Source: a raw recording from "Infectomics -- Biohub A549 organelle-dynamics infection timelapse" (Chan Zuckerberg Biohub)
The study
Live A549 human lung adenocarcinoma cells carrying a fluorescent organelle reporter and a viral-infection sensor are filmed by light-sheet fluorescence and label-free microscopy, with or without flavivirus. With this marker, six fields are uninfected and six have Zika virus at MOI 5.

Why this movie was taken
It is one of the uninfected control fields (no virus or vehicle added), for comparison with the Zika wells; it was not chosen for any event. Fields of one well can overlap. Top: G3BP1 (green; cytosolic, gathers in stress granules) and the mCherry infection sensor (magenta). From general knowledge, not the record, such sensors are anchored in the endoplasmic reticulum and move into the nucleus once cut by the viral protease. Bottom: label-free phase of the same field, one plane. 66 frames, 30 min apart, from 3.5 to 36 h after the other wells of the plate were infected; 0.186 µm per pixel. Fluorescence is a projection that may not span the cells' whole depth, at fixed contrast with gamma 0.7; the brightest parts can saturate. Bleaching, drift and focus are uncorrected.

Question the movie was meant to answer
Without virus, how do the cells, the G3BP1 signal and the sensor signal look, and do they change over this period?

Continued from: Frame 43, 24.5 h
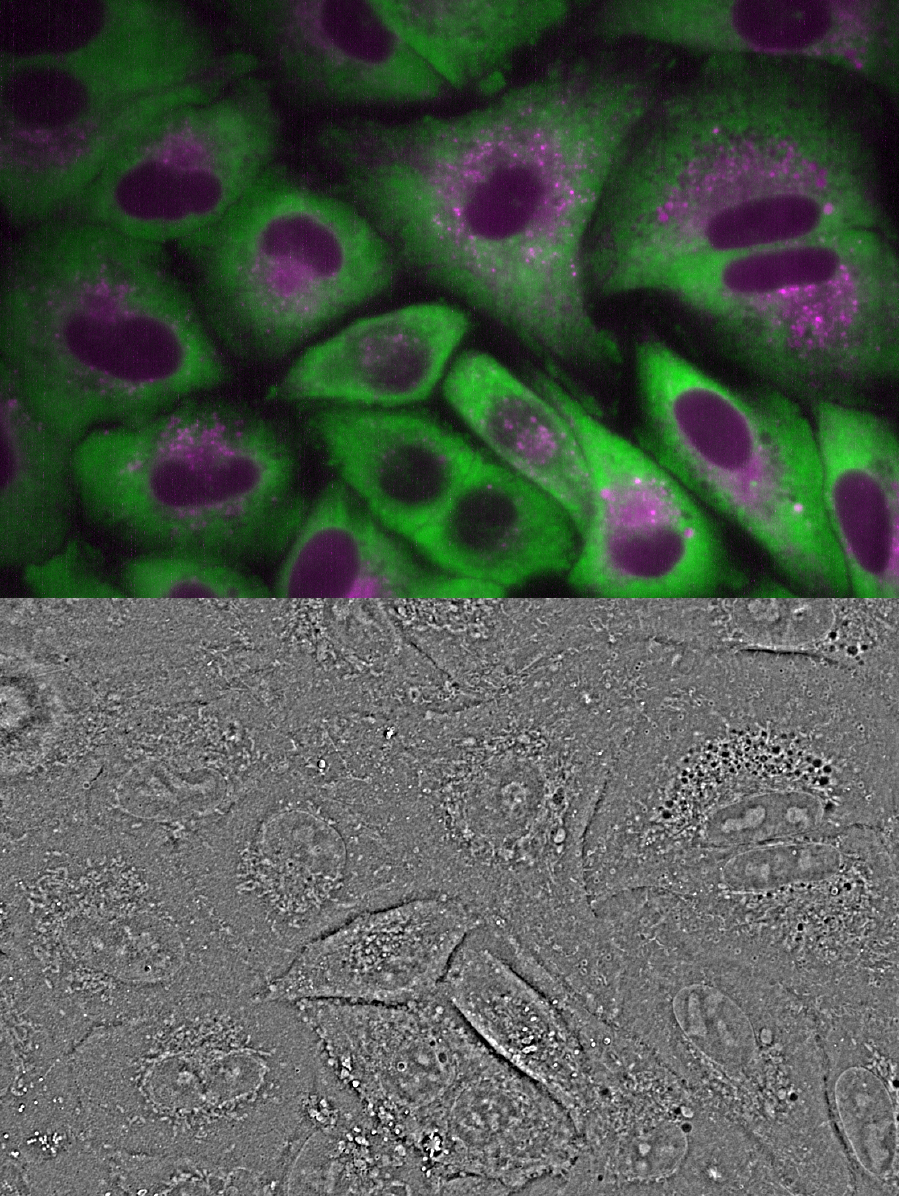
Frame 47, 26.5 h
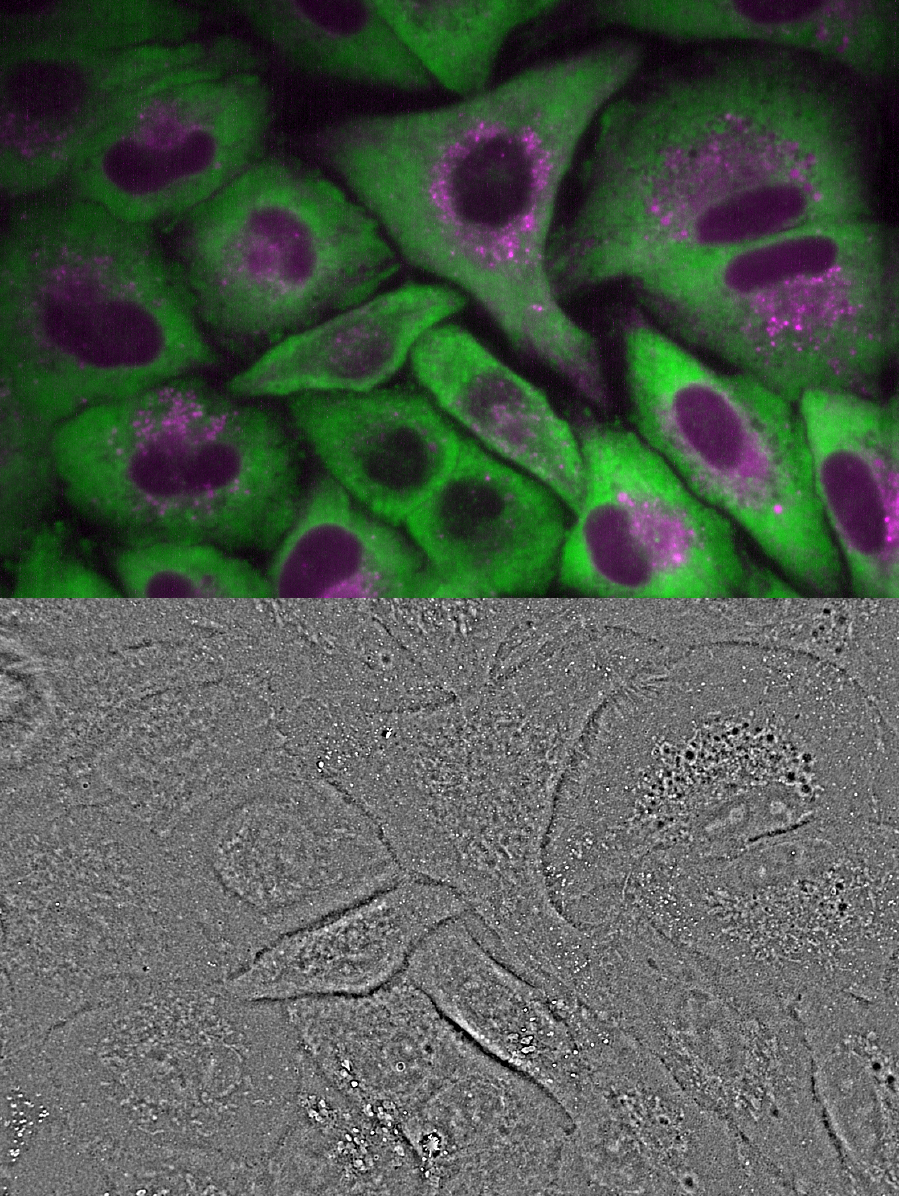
The central cell is probably preparing to divide. Through 26.0 h it stays broad and flat; by 26.5 h its sides have pulled in to concave arcs while long arms remain at its corners, as expected when contractility rises but some adhesions still hold. G3BP1 looks brighter in the shrunken body, probably because the cytoplasm has thickened. Its nucleus has become rounder, with a mottled, slightly ragged rim and less sensor signal, and puncta crowd around it. Prophase fits, with chromatin condensing before the envelope breaks down, but a migrating cell contracting its edges could look similar. Its nucleolus fades in phase, though other nuclei lose detail too, so focus may contribute.

The pointed daughter's nucleus and puncta turn together through roughly a quarter-circle, so the polarity I described at 24.5 h was not lasting. This is another case of apparent nucleus–centrosome coupling. The neighbouring inner sister edges toward the contracting cell. G3BP1 remains granule-free, and no nucleus gains diffuse sensor.

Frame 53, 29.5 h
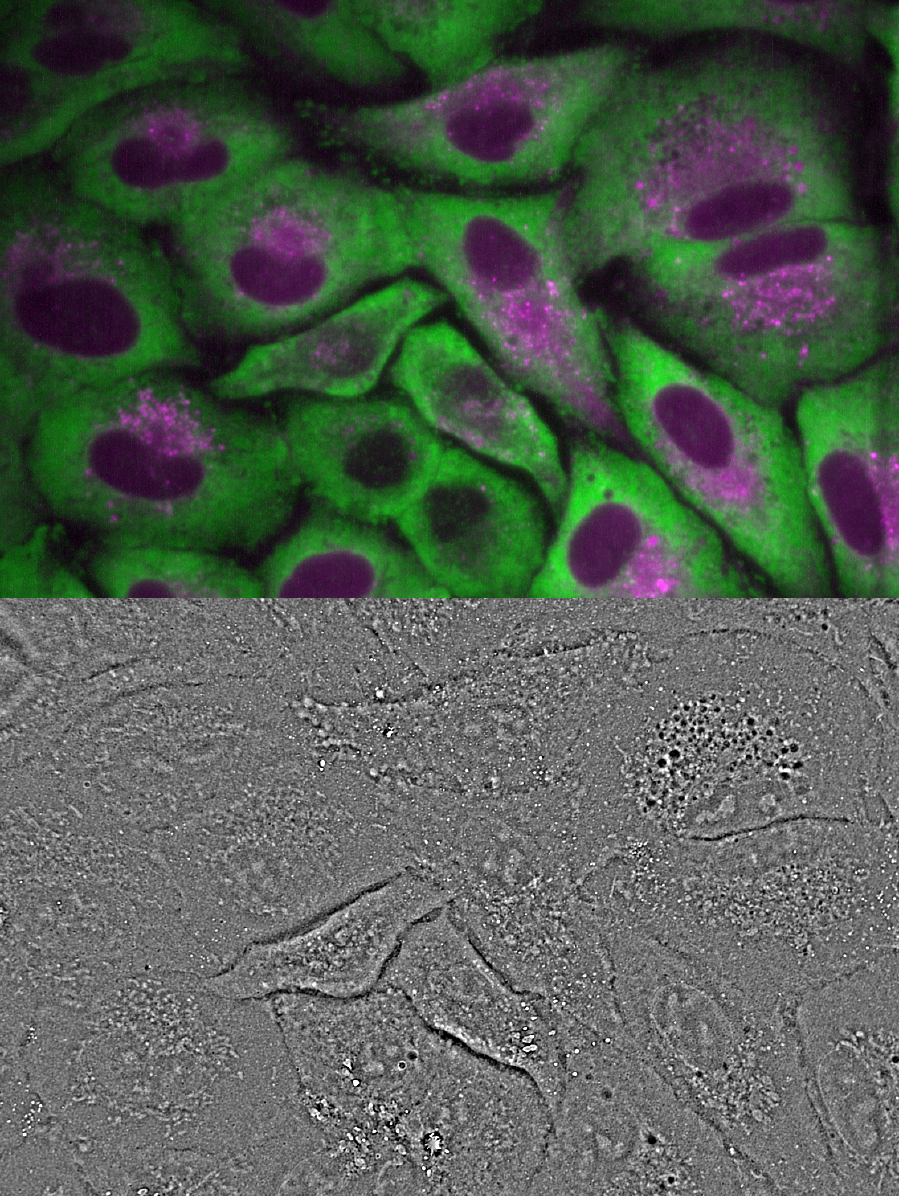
The central cell has divided, which confirms prophase at 26.5 h. Half an hour later it is in anaphase: two G3BP1-free chromosome masses lie apart with G3BP1-filled cytoplasm between them, in a shrunken body with a slight waist. Retraction fibres and G3BP1-bearing remnants mark its old footprint. By 27.5 h two daughters are respreading, the lower one down the mother's former arm, so retained adhesions probably guide them again. Their small nuclei swell and smooth over the next two hours. Puncta sit mainly on the sides facing away from the sister, as expected near the former spindle poles.

The daughter nuclei regain a faint, even sensor signal like their neighbours', whereas the mother's nucleus had darkened. Perhaps a small soluble mCherry pool leaked out as the envelope loosened and was then re-imported; no increase beyond baseline suggests cleavage.

The round neighbour meets the lower daughter, while its puncta move off its nucleus into a new notch. G3BP1 remains granule-free.

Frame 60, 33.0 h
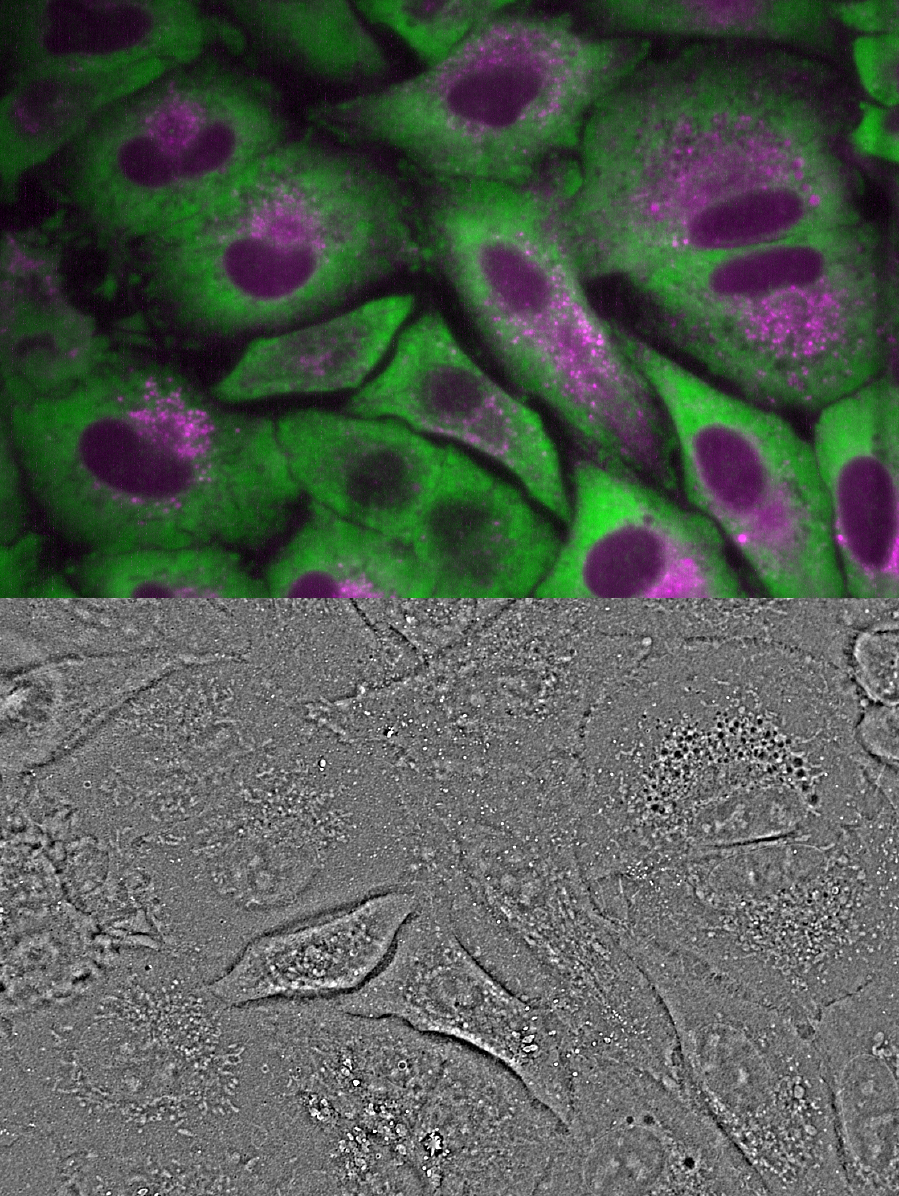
A new run of divisions passes through cells around the field edge while the interior stays stable. A large flat cell still has a broad nucleus and G3BP1-rich cytoplasm at 32.5 h; by 33.0 h two rough bodies lie either side of a dark phase cleft, with frayed fibres along the old footprint. That fits late cytokinesis, with daughters beginning to respread. Both signals look weak, probably because the rounded daughters rose out of the imaged depth, so this is not evidence of membrane rupture or infection.

At the opposite edge, a cell is rounded by 32.0 h and is two apposed bodies by 33.0 h. Above, a cell cut by the border becomes a smooth ball at 32.5 h, its nuclear outline lost, and nuclear shadows are back half an hour later. A fourth edge cell also appears as a tethered ball at 32.5 h, with a hazy nucleus in its place by 33.0 h. Their mitoses fall within about an hour, which may be chance.

The crescent nucleus in the upper cell pinches into two lobes with sensor puncta between them, probably as the centrosome–Golgi indentation deepens. Intact cells show no clear G3BP1 granules, and their nuclear sensor stays at baseline.

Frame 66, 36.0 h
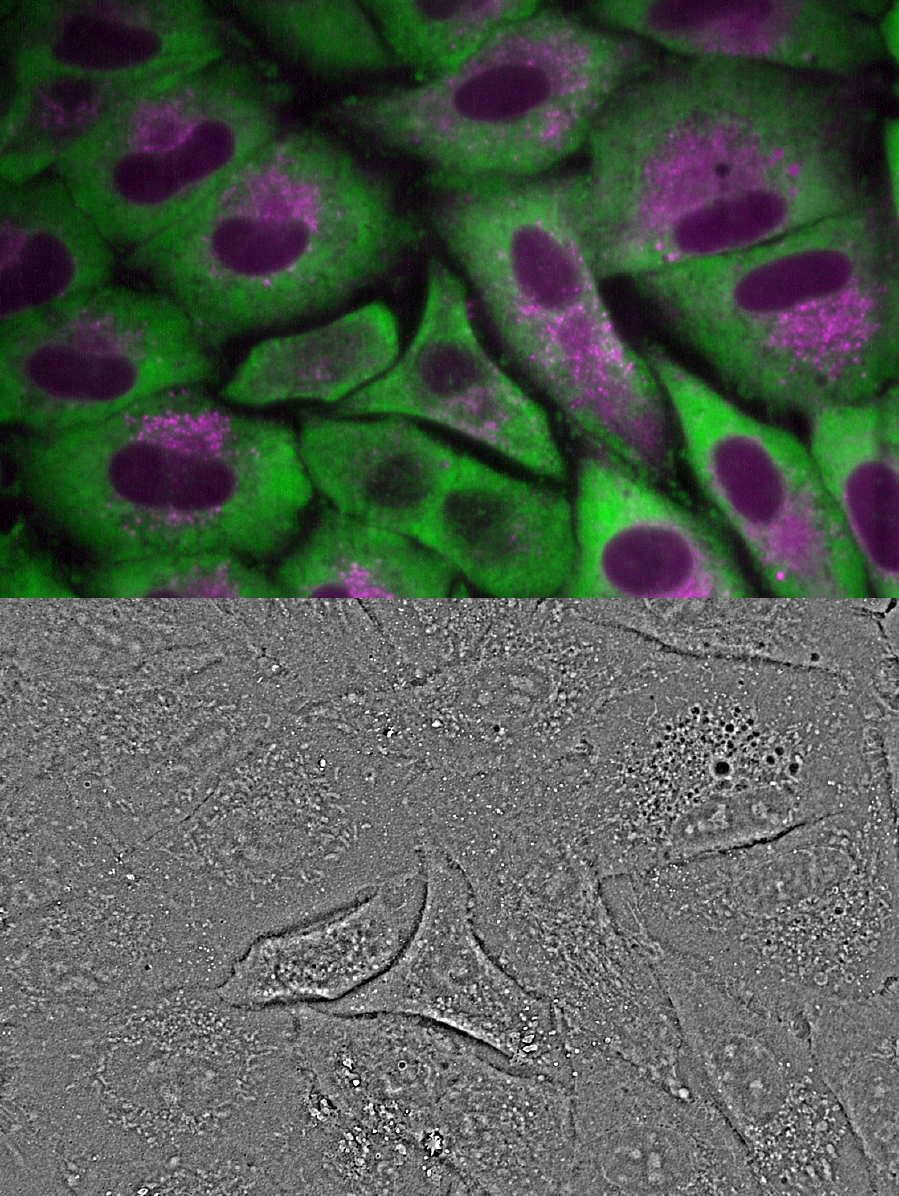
The two daughters at the field edge finish respreading and rebuild interphase order. By 33.5 h each has a nucleus and G3BP1-rich cytoplasm, and by 36.0 h both are smoothly spread with broad nuclei and sensor puncta beside them. Recovery of both signals as they flatten fits cells settling back into the imaged depth.

In the outer sister of the parallel-nuclei pair, one phase-dark body becomes prominent from about 34.0 h and grows from roughly 1.5 to 2.4 µm across. It excludes both G3BP1 and sensor, whereas some of its dark neighbours are filled with sensor. A fluid-filled endosomal vacuole that has received little sensor is likely, enlarging by fusion or fluid uptake. A lipid droplet fits less well: lipid is optically dense and should look bright here, like the nucleoli, although focus can reverse contrast. The sisters' nuclei slide further apart along their boundary.

The pinched nucleus in the upper cell rejoins into a thick dumbbell as its puncta open into a ring, again supporting reversible indentation.

Across the movie, growth, division and crowding reshape the sheet, yet G3BP1 forms no clear granules and nuclear sensor never rises convincingly: a stable baseline for comparison with Zika.

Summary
These A549 cells grow as a motile epithelial sheet that spreads over bare substrate and closes its gaps, mostly by 24.5 h. Actin-driven margins probably advance and retract repeatedly, while organelles appear to follow the microtubules and centrosome. About a dozen cells divide between about 5.5 and 33 h, with clusters at 20–22 h and, mostly at the field edges, at 32–33 h. Each rounds up, usually on retraction fibres, loses its nuclear boundary, then makes daughters that respread and rebuild nuclei within one to two hours.

G3BP1 stays dispersed throughout, entering the former nuclear area in mitosis and being excluded again afterward. Sensor puncta gather beside nuclei, scatter and regroup, and notched nuclei often turn with them. A weaker sensor haze forms a rim around the nucleus in the brightest cells.

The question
The movie answers this clearly for distribution and partly for intensity. Without virus, cells stay attached, move and divide, with no confirmed death. G3BP1 is cytosolic and granule-free from 3.5 to 36.0 h, including through the divisions near 10.5, 20.5 and 27.0 h. Interphase nuclei keep a low sensor signal: its ratio to the surrounding cytoplasm typically lies near 0.7–0.9 and never exceeds about 1.3, whereas in one Zika field measured the same way single nuclei exceed 3 from 18 h and bright G3BP1 granules appear by 21 h. Compare 3.5, 14.5, 24.5 and 36.0 h.

G3BP1 dims by about a third to 25.5 h and then partly recovers; other control fields and the Zika field follow a similar course. Sensor signal drops near 9 h and rises at 18.5 h across the field, with similar steps in other fields and another well. These shared changes are probably imaging (bleaching, focus or illumination), so intensity needs calibration. The perinuclear sensor also becomes more extensive and hazy. The nuclear rim and haze fit ER anchoring, although no ER marker confirms it, and much of the bright signal is punctate. One field cannot establish variability between wells.

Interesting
1. Nuclei indent beside sensor puncta, turn with them and become smooth again (7.0–36.0 h). The centrosome–Golgi region may press on the nucleus through dynein-driven forces. The association is strong but the mechanism is a guess. Centrosome, Golgi and lamin markers with dynein inhibition would test it.

2. Some divisions give most sensor puncta to one daughter (14.5, 22.0 h), matching their one-sided position in the mother. Unequal lysosome inheritance could make sisters differ in sensor background. I am moderately sure of the asymmetry. The organelle is probably endolysosomal, because in the outer sister larger sensor-filled spots coincide with G3BP1-excluding vacuoles, and mCherry stays fluorescent in lysosomes (PMC3931630). LysoTracker or LAMP1 with three-dimensional lineage tracking would test both.

3. The parallel-nuclei sisters stay side by side and undivided for 32.5 h while neighbours divide, and the outer one gains phase-dark bodies, typically about five at a time before 20 h and 10–20 after 22 h. Up to about 20 h, nine in ten contain more sensor than their surroundings and nearly all exclude G3BP1, so swollen endolysosomes, perhaps fed by macropinocytosis, fit better than lipid droplets. In other cells macropinosomes acquire LAMP1 and can fuse with lysosomes (PMC4973667). Sharper focus may exaggerate the increase. Cell-cycle exit is speculative. FUCCI, fluid-phase dextran, LAMP1 and a neutral-lipid dye would distinguish these.

